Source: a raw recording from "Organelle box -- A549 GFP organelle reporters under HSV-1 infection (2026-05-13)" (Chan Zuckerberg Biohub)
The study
Live A549 human lung adenocarcinoma cells, each well carrying one GFP-tagged organelle marker, are left uninfected or given mCherry-tagged herpes simplex virus 1 (HSV-1) at MOI 3 and imaged by spinning-disk confocal.

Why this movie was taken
It is one of 16 infected fields with the LAMP1 marker; 9 uninfected fields from well A3 are the control. The collection records organelles, cell shape, virus reporter and nuclei together over time; this field was not chosen for what it shows. Four panels of one field: top left, GFP-LAMP1 (lysosome marker), maximum projection that may not span the full cell depth; top right, label-free phase reconstructed from brightfield, one plane; bottom left, the virus's mCherry, which fills infected cells, one plane; bottom right, Hoechst (DNA), one plane. Eight frames, at 0, 3, 6, 9, 12, 15, 18 and 21 h after virus was added; 0.352 µm per pixel. Cells can move, divide or detach unseen between frames. Fluorescence is shown at gamma 0.7 with fixed contrast and may saturate; bleaching, drift and focus are not corrected. Fields of one well may overlap and are not independent replicates.

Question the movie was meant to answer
Do the LAMP1 signal, cell shape, nuclei and viral mCherry change over 21 h after virus addition, and if so when and in which cells?

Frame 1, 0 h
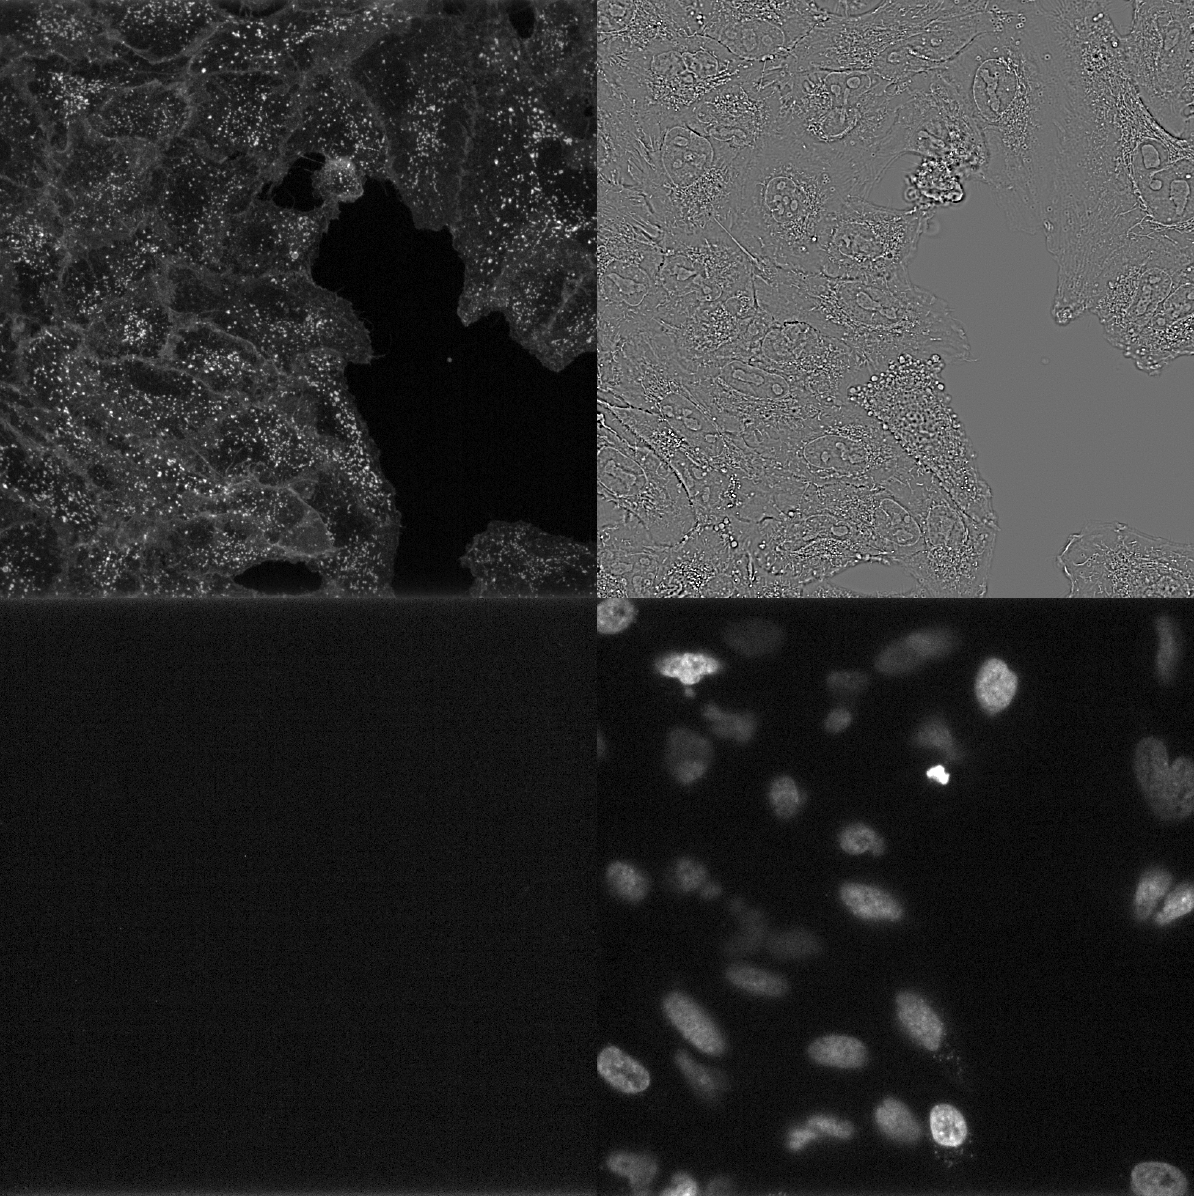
These A549 cells form a flat epithelial sheet with a free edge. LAMP1, a heavily glycosylated protein of the late endosome and lysosome membrane, marks the compartments that digest endocytosed and autophagic cargo and, in other cells, move along microtubules and can fuse with the plasma membrane. HSV-1 enters by fusing at the surface or from endosomes, sends its capsids along microtubules to nuclear pores, then transcribes and replicates its DNA in the nucleus. The experiment asks whether lysosomes, cell shape and nuclei change as the mCherry reporter reveals viral gene expression. At MOI 3, about 95% of cells would ideally receive infectious virus, though not necessarily in synchrony.

At 0 h the sheet has no detectable reporter expression, as expected before viral proteins are made. LAMP1 lies in many separate puncta, clustered near some nuclei and scattered in others, with fainter signal along cell borders that probably reflects a surface pool, perhaps raised by overexpression. Most cells are spread, with smooth oval or lobed nuclei and visible nucleoli. Some damage predates infection: a refractile cell at the gap has compact, very bright DNA, probably dying, and an edge cell is vesicle-filled and beaded along its border despite an intact nucleus. Neither can be attributed to virus.

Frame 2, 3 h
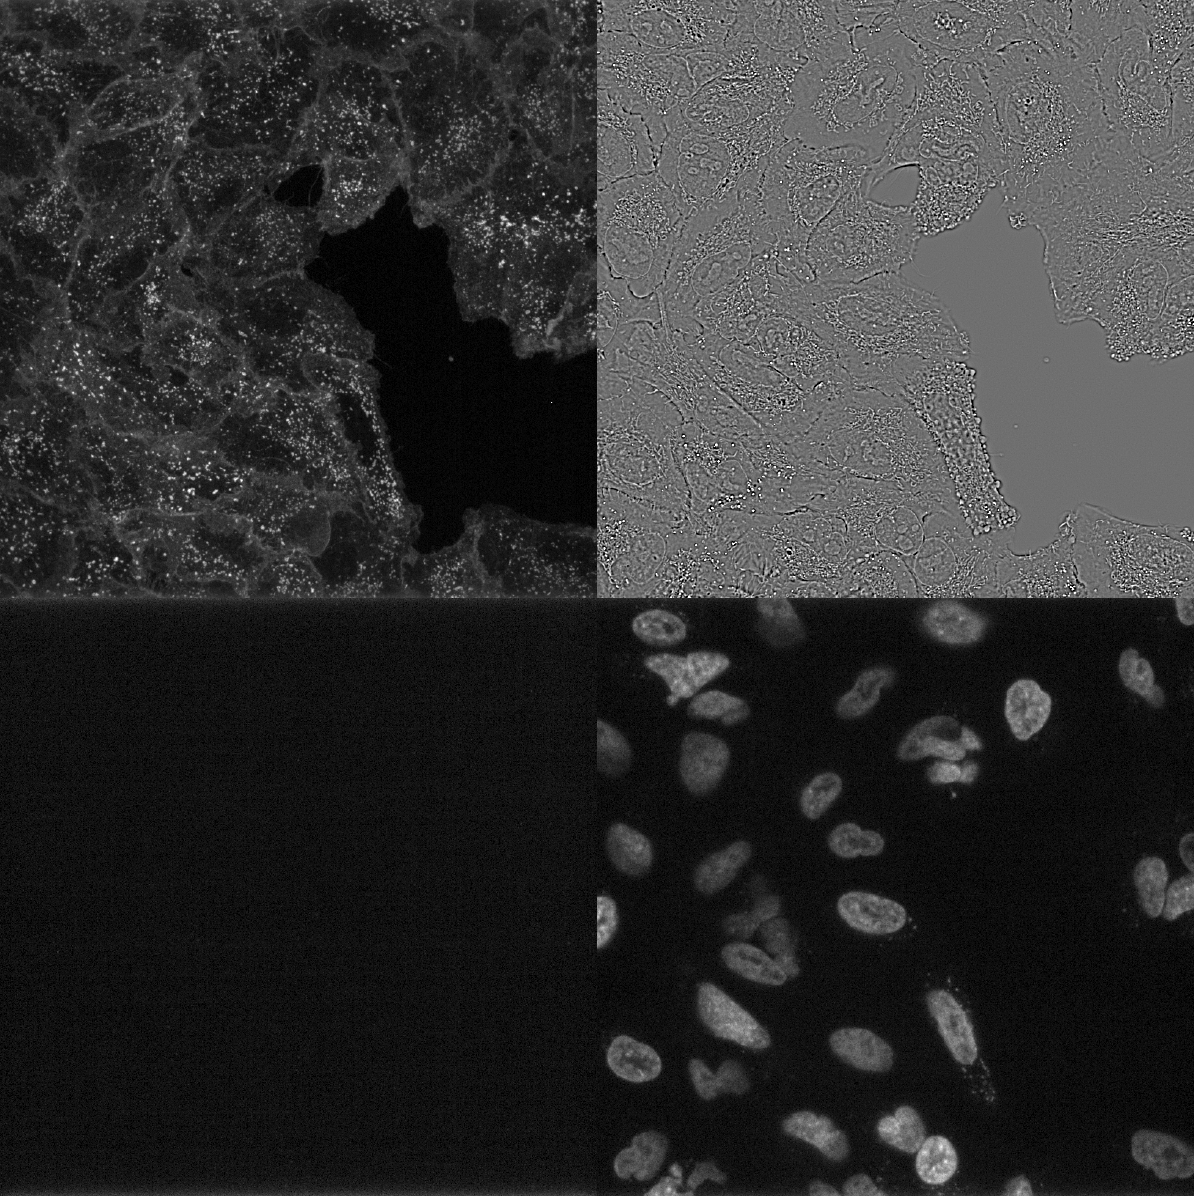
Three hours after virus addition, these cells still behave as a living, motile epithelial sheet, with no detectable mCherry to identify productive infection. Immediate-early transcription could already be under way, since the reporter must still be made, fold and mature. Cells keep spreading: the cell across the gap now touches the lower sheet, and a small opening at the sheet's lower border has closed. LAMP1 remains in many separate puncta, without sheet-wide clustering or loss.

The vesicle-filled edge cell has become narrower and longer but keeps an intact nucleus. The Hoechst specks around it, already faintly present at 0 h, are probably dye in vesicles or mitochondrial DNA rather than viral replication. Nuclei elsewhere look sharper, largely because focus improved.

The refractile cell with compact DNA is gone, and a spread cell with lobed nuclei occupies its place. My earlier "probably dying" is therefore less secure: it may have detached, or been mitotic and flattened again.

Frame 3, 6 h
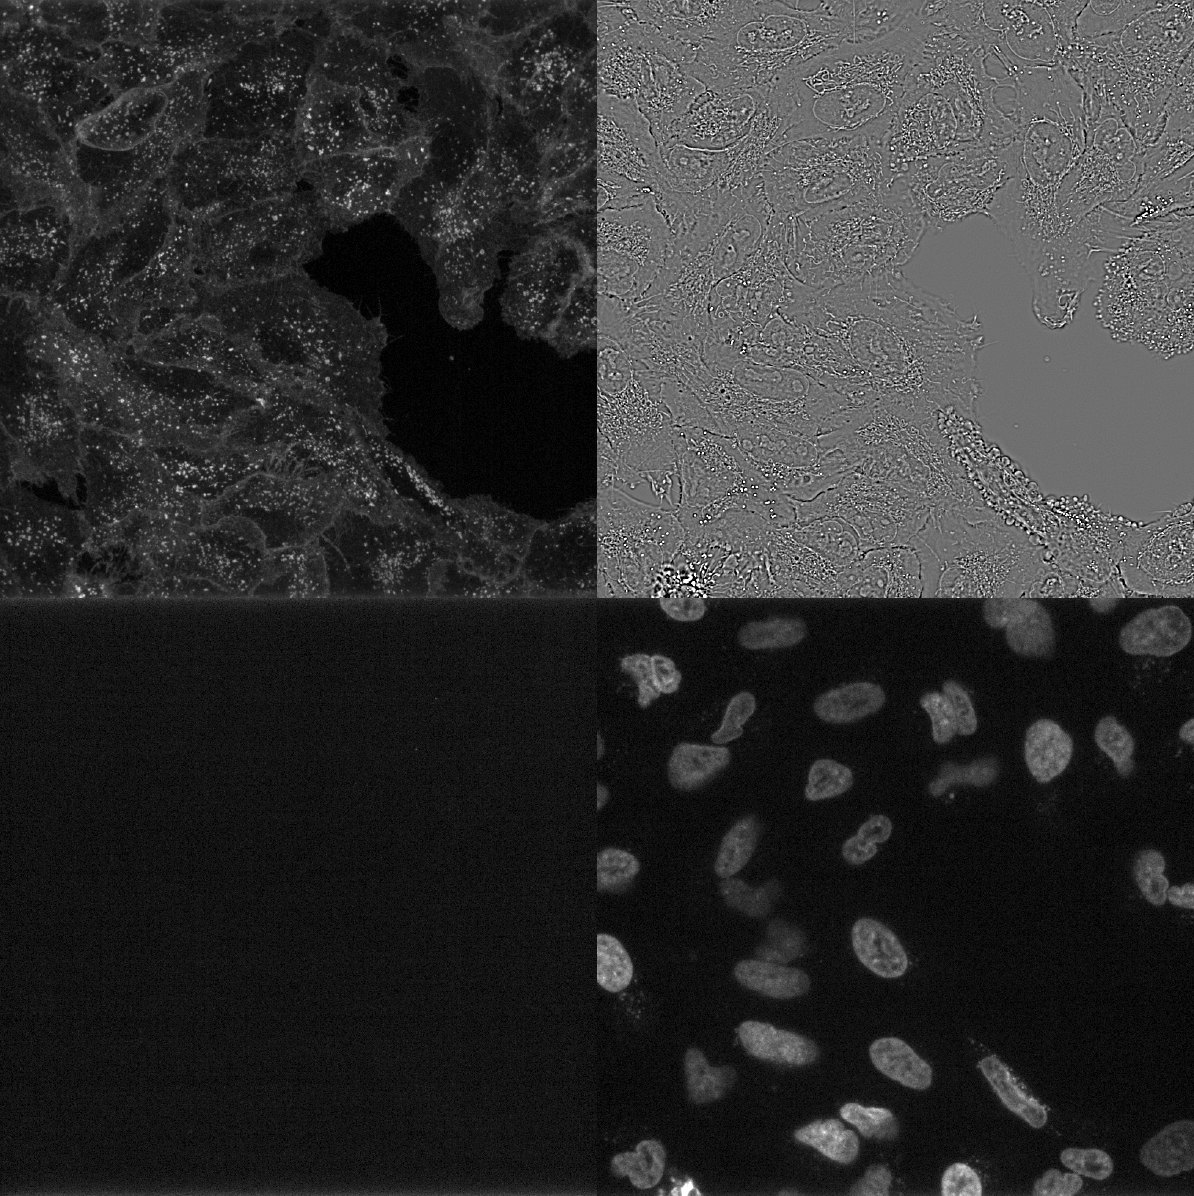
The sheet is still remodelling its edge, and productive infection cannot yet be recognised: no cell is visibly mCherry-positive at 6 h. Only the vesicle-filled cell averages slightly above background, a trace that autofluorescence in a shrinking cell could explain. In other cells HSV-1 DNA replication can have begun by now, so a reporter lag is possible, but no nucleus clearly shows the enlargement or marginated chromatin of advanced infection.

Across the gap, one cell pushes a blunt lobe into open space while its neighbour draws in to a compact, granular body, leaving thin strands that are probably retraction fibres. The opening inside the sheet has nearly closed, but a new one has appeared near the lower left. The vesicle-filled cell now lies stretched along the edge against the lower sheet, its nucleus longer and thinner, probably under tension.

At the lower border a cell has become refractile with compact, very bright DNA, which fits mitosis or death. LAMP1 remains punctate, looser in some cells and nearer the nucleus in others, with no uniform shift. Cytoplasmic Hoechst specks now also flank a nucleus at the left edge, so they are not peculiar to the vesicle-filled cell.

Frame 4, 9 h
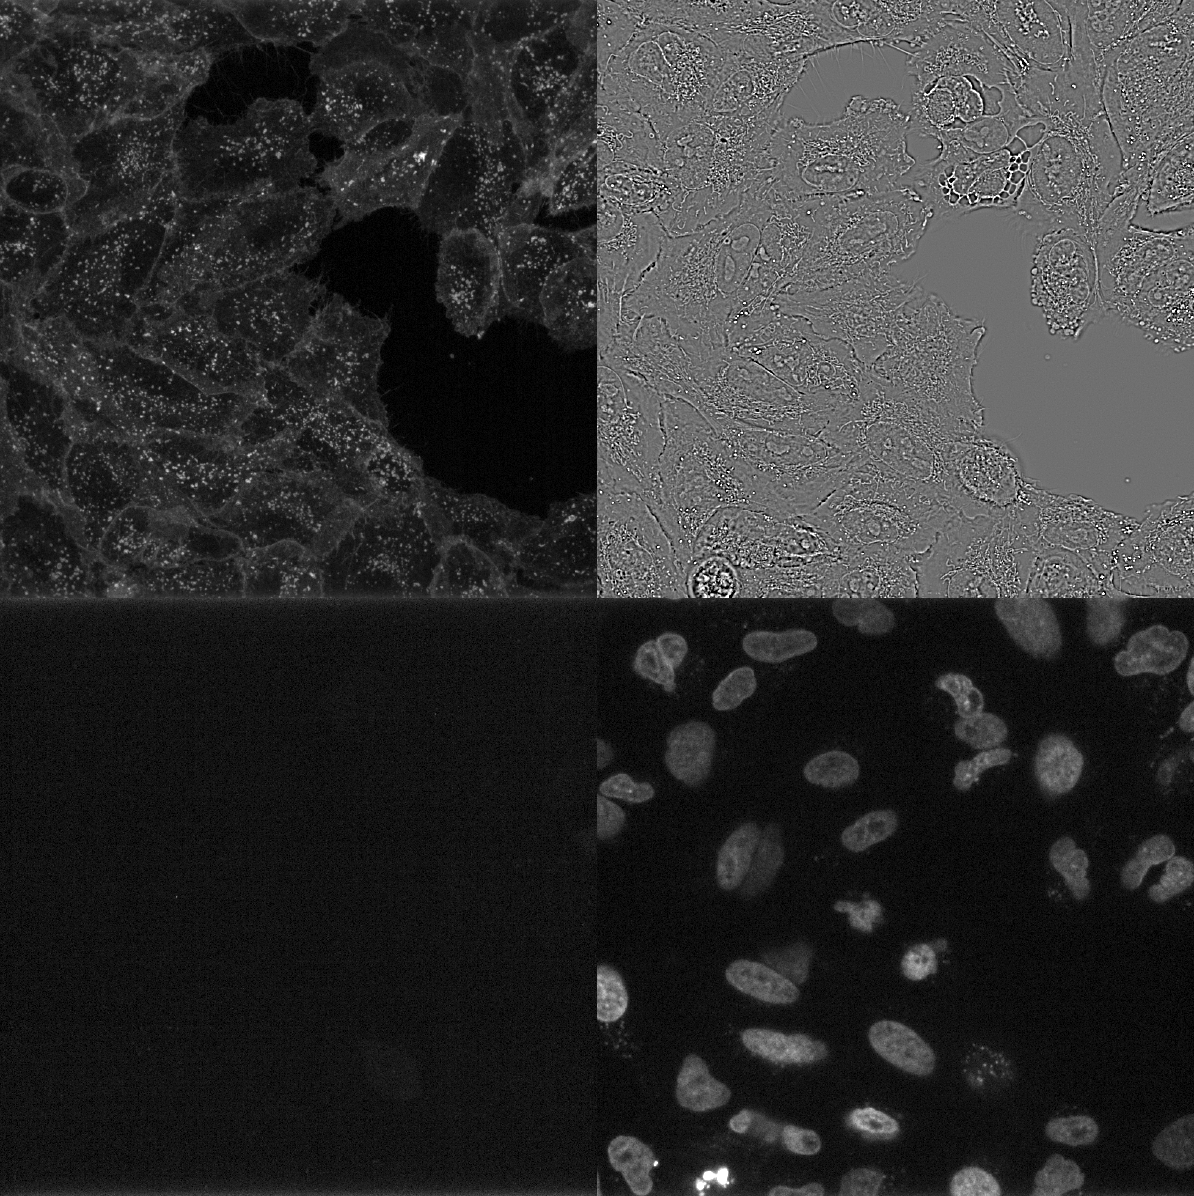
The viral reporter is probably beginning to appear, in more than one cell, as the sheet comes under stress. mCherry is faint but clear in a cell cut by the right margin of the field and in the vesicle-filled edge cell, and barely detectable in a cell by a new upper opening, whose nucleus already looks hollow. The vesicle-filled cell has shortened and rounded, but its total signal has about doubled since 6 h, so rounding alone does not explain it; autofluorescence in this already abnormal cell remains possible. Its long nucleus is no longer distinct, leaving scattered Hoechst specks, though rounding may have lifted it out of plane.

Some cells are losing spread area. At the gap a cell has contracted to a compact, granular body, probably the one that pushed out the lobe, and an opening has appeared in the upper sheet, although the lower-left one has closed. One cell has filled with large vacuoles, with bright LAMP1 clumps beside them, probably swollen endosomes or macropinosomes.

Near the free edge, one large oval nucleus has been replaced by two small, crumpled or compact ones on either side of its site, together holding about as much DNA signal as before. A division is therefore likelier than viral damage; neither cell has detectable mCherry.

The lower-border cell's DNA is now several very bright balls, favouring apoptosis over mitosis. LAMP1 elsewhere stays punctate.

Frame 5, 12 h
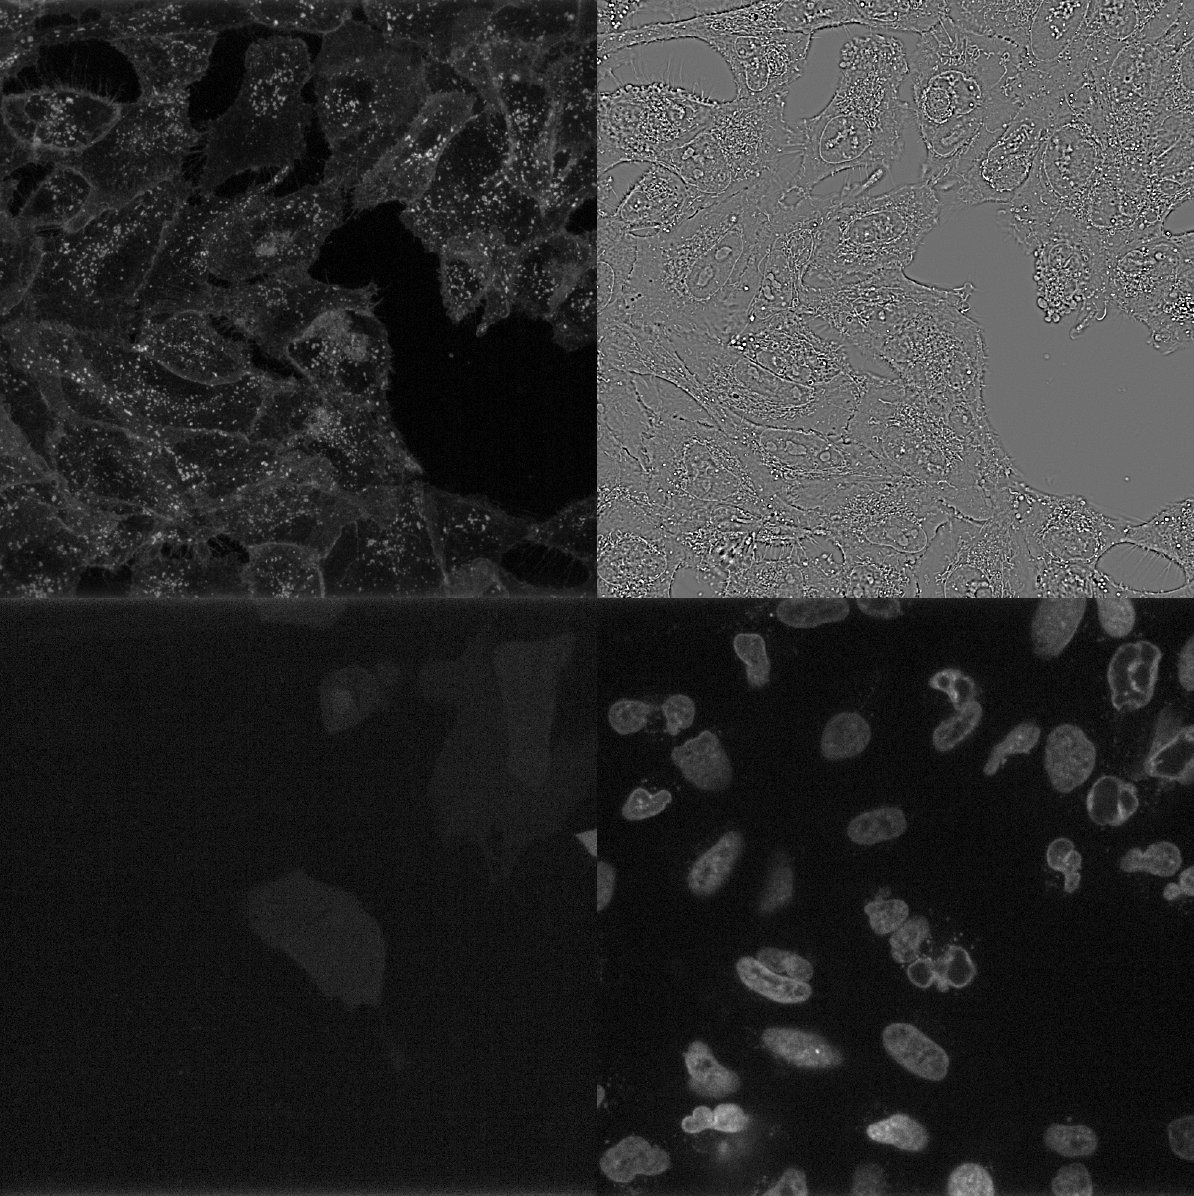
HSV-1 infection is now clearly productive, and reporter and nuclear change coincide. Several cells carry mCherry throughout: the brightest at the right margin, others at the top, a group in the upper right sheet, one by the upper opening and one at the free edge. Many of their nuclei have hollow interiors rimmed by DNA, and some look enlarged. This fits host chromatin pushed outward by expanding viral replication compartments, as known from other cells [PMC6832731]. The nucleus by the upper opening already looked hollow at 9 h, when its reporter was only just detectable, so in this cell the two began within the same interval. Most cells remain mCherry-negative, so onset is asynchronous, as in other cultures [PMC5671993].

LAMP1 has gathered beside the nucleus in the positive edge cell, but stays punctate in the other positive cells.

The vesicle-filled cell has left its place. The positive edge outline sends a faint mCherry tail to that site and holds similar Hoechst specks, a hollow lobed nucleus and two smooth ones, probably the daughters seen at 9 h. It may therefore combine the vesicle-filled cell with neighbours, by overlap or fusion.

The vacuolated cell has lost its vacuoles, so that swelling was probably reversible. The apoptotic-looking body has broken up or lifted away, leaving a blurred DNA haze, and openings in the sheet are widening, including between uninfected-looking cells.

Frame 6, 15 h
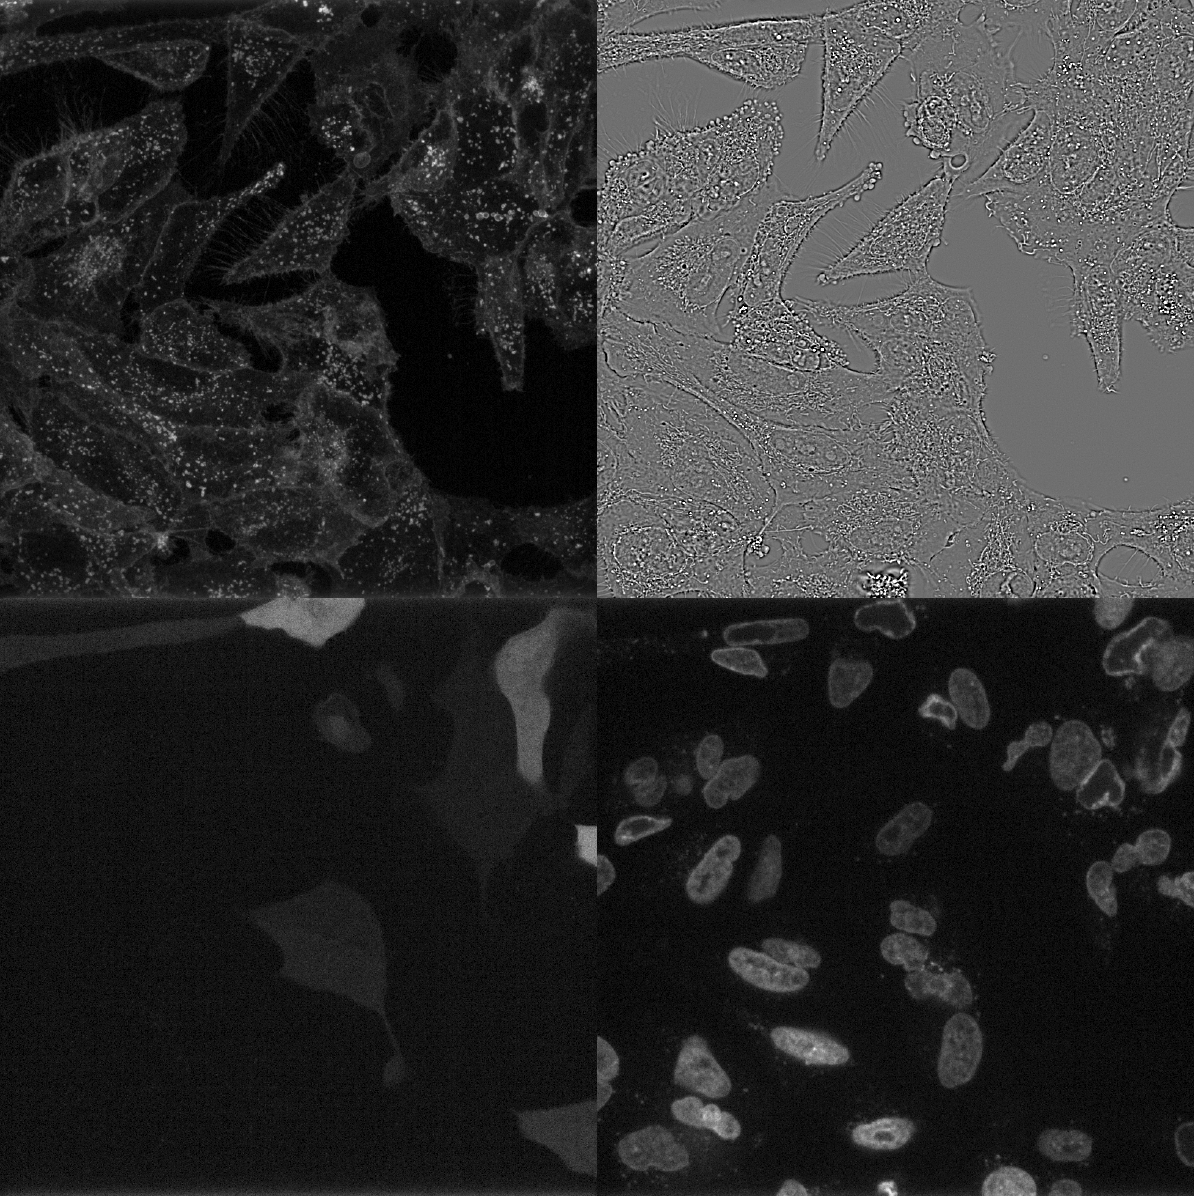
Viral expression is now strengthening in some cells and starting in others, while cell retraction spreads beyond them. mCherry has risen sharply in cells at the top, upper right and right edge, and a cell at lower right is newly positive; its nucleus already looked rimmed at 12 h without reporter, suggesting that nuclear change can precede detectable reporter. A reporter-negative wedge cell in the upper sheet now has a similarly DNA-lined nucleus. The brightest top and upper-right cells have hollow nuclei rimmed by DNA, consistent with expanding replication compartments. By the upper opening, a weakly positive cell's nucleus has shrunk and crumpled, so reporter level does not simply track damage.

Upper-sheet cells have pulled into wedges trailing retraction fibres, probably through lost adhesion and contraction. Several lack mCherry, so early infection, neighbour effects or general stress remain possible. At the lower border a new refractile body with very bright DNA has appeared, also without mCherry.

LAMP1 is clustered in the bright upper-right cell, but also near a reporter-negative nucleus, so clustering is not specific to reporter-positive cells.

The positive edge outline stays dim, with a thin, bulb-tipped tail. Two mCherry levels now meet at a sharp boundary inside it, favouring two adjoining or overlapping cells over one. Its hollow nuclear profiles are no longer evident, making my 12 h reading there less secure; focus or overlap may have contributed.

